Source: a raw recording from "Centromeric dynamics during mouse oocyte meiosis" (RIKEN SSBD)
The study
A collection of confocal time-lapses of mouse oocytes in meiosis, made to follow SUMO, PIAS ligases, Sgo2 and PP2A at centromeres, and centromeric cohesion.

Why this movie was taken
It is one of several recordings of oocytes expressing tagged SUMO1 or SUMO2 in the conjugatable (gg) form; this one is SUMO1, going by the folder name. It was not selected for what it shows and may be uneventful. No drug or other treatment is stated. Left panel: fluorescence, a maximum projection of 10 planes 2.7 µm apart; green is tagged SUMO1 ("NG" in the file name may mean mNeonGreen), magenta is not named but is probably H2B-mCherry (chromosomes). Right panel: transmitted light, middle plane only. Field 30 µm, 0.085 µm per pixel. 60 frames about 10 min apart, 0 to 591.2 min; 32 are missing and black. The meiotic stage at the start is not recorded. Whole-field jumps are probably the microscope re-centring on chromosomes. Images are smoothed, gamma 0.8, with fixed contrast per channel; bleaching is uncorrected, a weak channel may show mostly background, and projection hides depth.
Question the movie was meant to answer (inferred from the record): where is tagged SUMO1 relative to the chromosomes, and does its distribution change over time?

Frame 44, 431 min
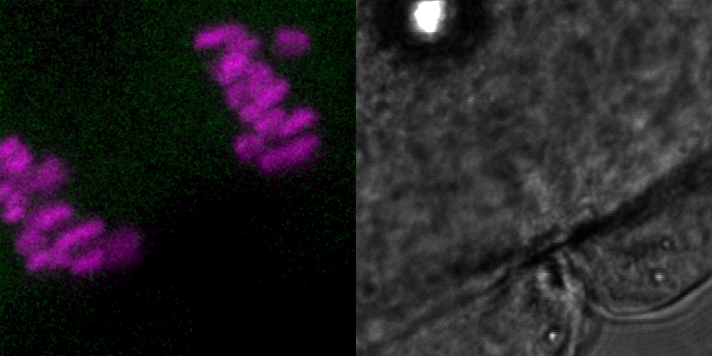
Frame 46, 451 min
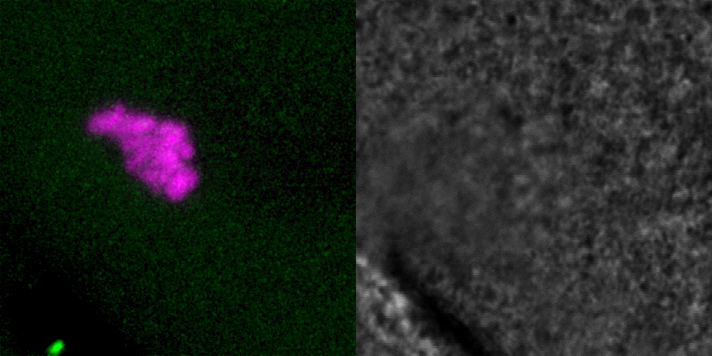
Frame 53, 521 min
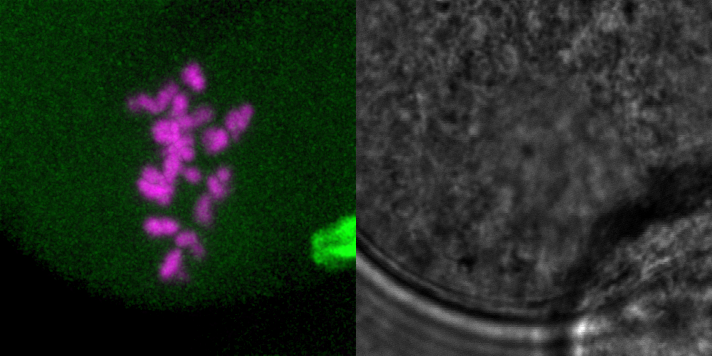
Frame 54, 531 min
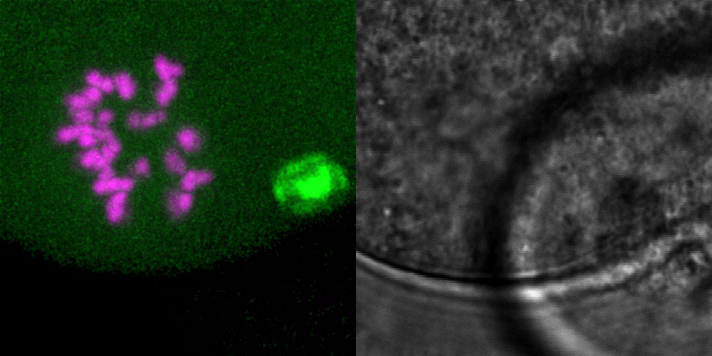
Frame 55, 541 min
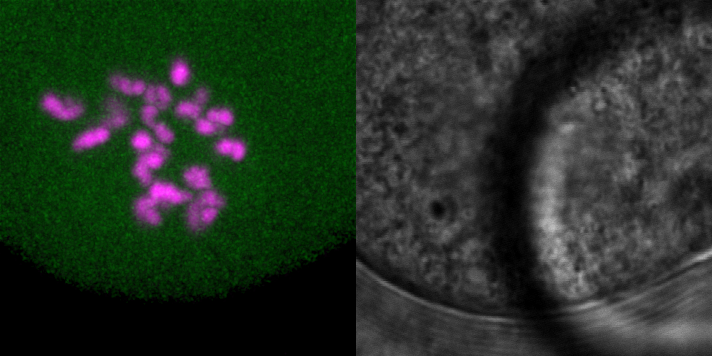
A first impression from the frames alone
SUMO1 briefly appears on chromatin between the meiotic divisions. Seen: after homologue separation SUMO1 rises on part of the clumped chromatin, reaching about 1.8 times its surroundings at 471 min, and fades as the mass loosens at 501-521 min. Equally bright metaphase chromosomes show no such signal, which argues against bleed-through. The earlier notes record it in one other SUMO1 oocyte and one SUMO2 oocyte, but not in two further SUMO1 oocytes. Known: CDK1 activity dips between meiosis I and II without interphase. Inference: conjugation of chromatin or centromere proteins, or an abortive start of envelope and pore assembly, could occur in that window. Coarse sampling could miss it in other oocytes.

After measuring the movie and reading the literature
SUMO1 briefly on chromosomes in some eggs
In two of the four mouse eggs examined, the small protein tag SUMO1 was enriched on the clumped chromosomes just after the first meiotic division, but not in the other two; its relative SUMO2 showed the same more strongly in both eggs examined, and the original study was probably about this behaviour of SUMO.

What could not be tested comes first: no movie offered carries non-conjugatable SUMO1, free fluorescent protein, a centromere marker or an envelope marker, and only a projection is available. Covalent conjugation, centromere identity and envelope assembly are therefore all untested.

After the first meiotic division the egg's chromosomes clump briefly without forming a nucleus and then spread for meiosis II. In this oocyte tagged SUMO1 gathers weakly on part of that clump. Relative to surrounding cytoplasm, green on the densest chromatin rises from 1.07 at 431 min to 1.66 at 471 min and falls to 1.11 at 521 min. From 461 to 491 min the excess is larger than at any place the same mask was moved to within the cell, and it is visible by eye. The reader's '1.8 times' is the brightest part; the clump average is about 1.4. A simpler null was less decisive (z 2.0-2.9), and some green also sat on the chromosomes at 0 min.

It is not spill from the chromosome channel: pixels of the same magenta brightness carry almost no green excess in metaphase and about 10 units at 471-481 min. Compaction alone is not enough, since L5 and L7 form dense clumps without excess. Projection and smoothing apply equally to those negatives and to the moved masks, so they are unlikely to have made the signal, though they hide depth.

The count limits the claim. The event is present in 2 of 4 SUMO1 oocytes, one of them (L4) from a single frame with the clump cut by the image edge, and in 2 of 2 SUMO2 oocytes, more strongly. It is not shown to be a regular behaviour of SUMO1, and coarse sampling is a poor excuse for the two negatives. In SUMO2 the signal covers the clump and then resolves into dots as the chromosomes loosen; a weak SUMO2 signal was already present in L11 metaphase, so there it is a rise, not a first appearance. No envelope-like rim was seen.

The record has no text. The source is very probably Ding et al. 2018, which I could not open; its title names a 'post-anaphase SUMO pathway'. The nearest paper I opened, PMC12436617, cites it for a SUMO and PIAS requirement after anaphase I. The file name puts SUMO1 beside SUMO2 in Figure 1E, so this comparison was probably shown.

Verdict: the observation is real in this oocyte; recruitment between divisions is the likeliest reading (about 70%) for the two positive SUMO1 oocytes; the phenomenon is probably what the source describes. Only the 2-of-4 variability could be new, and it is thin.

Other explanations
1. Non-specific or non-covalent trapping in compact chromatin (15%). For: signal tracks clump density (r up to 0.46 in L1, 0.67 in L4); no non-conjugatable control. Against: absent in equally compact L5 and L7; SUMO2 dots persist while the mass loosens. Not excluded for SUMO1.
2. Magenta bleed-through or thickness of the clump (5%). For: green follows magenta within the clump. Against: matched-brightness test in L1 and L4 (L4 magenta >230: 4.4 at frame 43, 31.3 at frame 51), and bright dense clumps in L5 and L7 (magenta mean up to 168-174) without excess.
3. Abortive envelope or pore assembly (5%). For: timing. Against: no rim seen. Untested without a marker.
4. Uneven cytoplasm near the spindle (3%). For: background is uneven, and the ring null gives only z 2.0-2.9. Against: plane fit and moved masks.
5. Green aggregates overlapping in projection (2%). For: bright aggregates occur; they gave false high values for the second chromatin set of L8 at frames 61-63. Against: those are compact and much brighter, and lie away from the clump in frames 47-50.

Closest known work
Nearest opened: PMC12436617 (passages). Same: cites a SUMO/PIAS requirement for cohesin after anaphase I in oocytes and says targets are unknown. Differs: no SUMO imaging in the passages read. Left as possibly new: only that SUMO1 enrichment varied between oocytes (2 of 4).
- Ding et al. 2018 Curr Biol (no PMC id found, not opened): nearest overall and very probably the source; may already show this.
- PMC9194678 (opened, passages). Same: SUMO gathers around chromosomes during and after meiotic resumption in fixed mouse oocytes. Differs: no live telophase I time course in the passages read.
- PMC11496499 (opened, passages). SUMO-2/3 with Aurora-B in mouse oocytes; cites Wang 2010 and Yuan 2014 on SUMO in oocytes. Differs: no post-anaphase chromatin course in the passages read.
- PMC8206635 (opened, passages). Review; nothing on this window in the passages read.
- PMC8445599 (not opened, abstract). SUMO-2 on RepoMan in late telophase of mitosis: similar timing, different cell and SUMO.

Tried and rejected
- Bleed-through by matched magenta brightness: rejected.
- Chance or gradient, by moved masks and plane fit: rejected for frames 47-50. The within-ring null was weaker (z 2.0-2.9); I relied on it less because the ring contains the real gradient, but it counts against.
- Coarse sampling as the reason for negative oocytes: unlikely for L5 and L7, which have 3-5 readable clumped frames, though each has black frames between.
- Nuclear rim: none seen.
- Positive control: the same measure finds the plain SUMO2 signal in L11 and L8.
- Projection: a maximum over 10 planes hides depth and can overlay objects, but the number of planes is the same for moved masks and for negative oocytes, so projection alone is unlikely to make the excess. It does prevent saying whether the signal lies on or beside chromatin in depth. Smoothing, gamma and clipped black affect size of ratios, not their timing.
- Not opened: SUMO2 L9 and L12 (limit of five). Papers opened without a SUMO match: PMC9656630, PMC8629431.

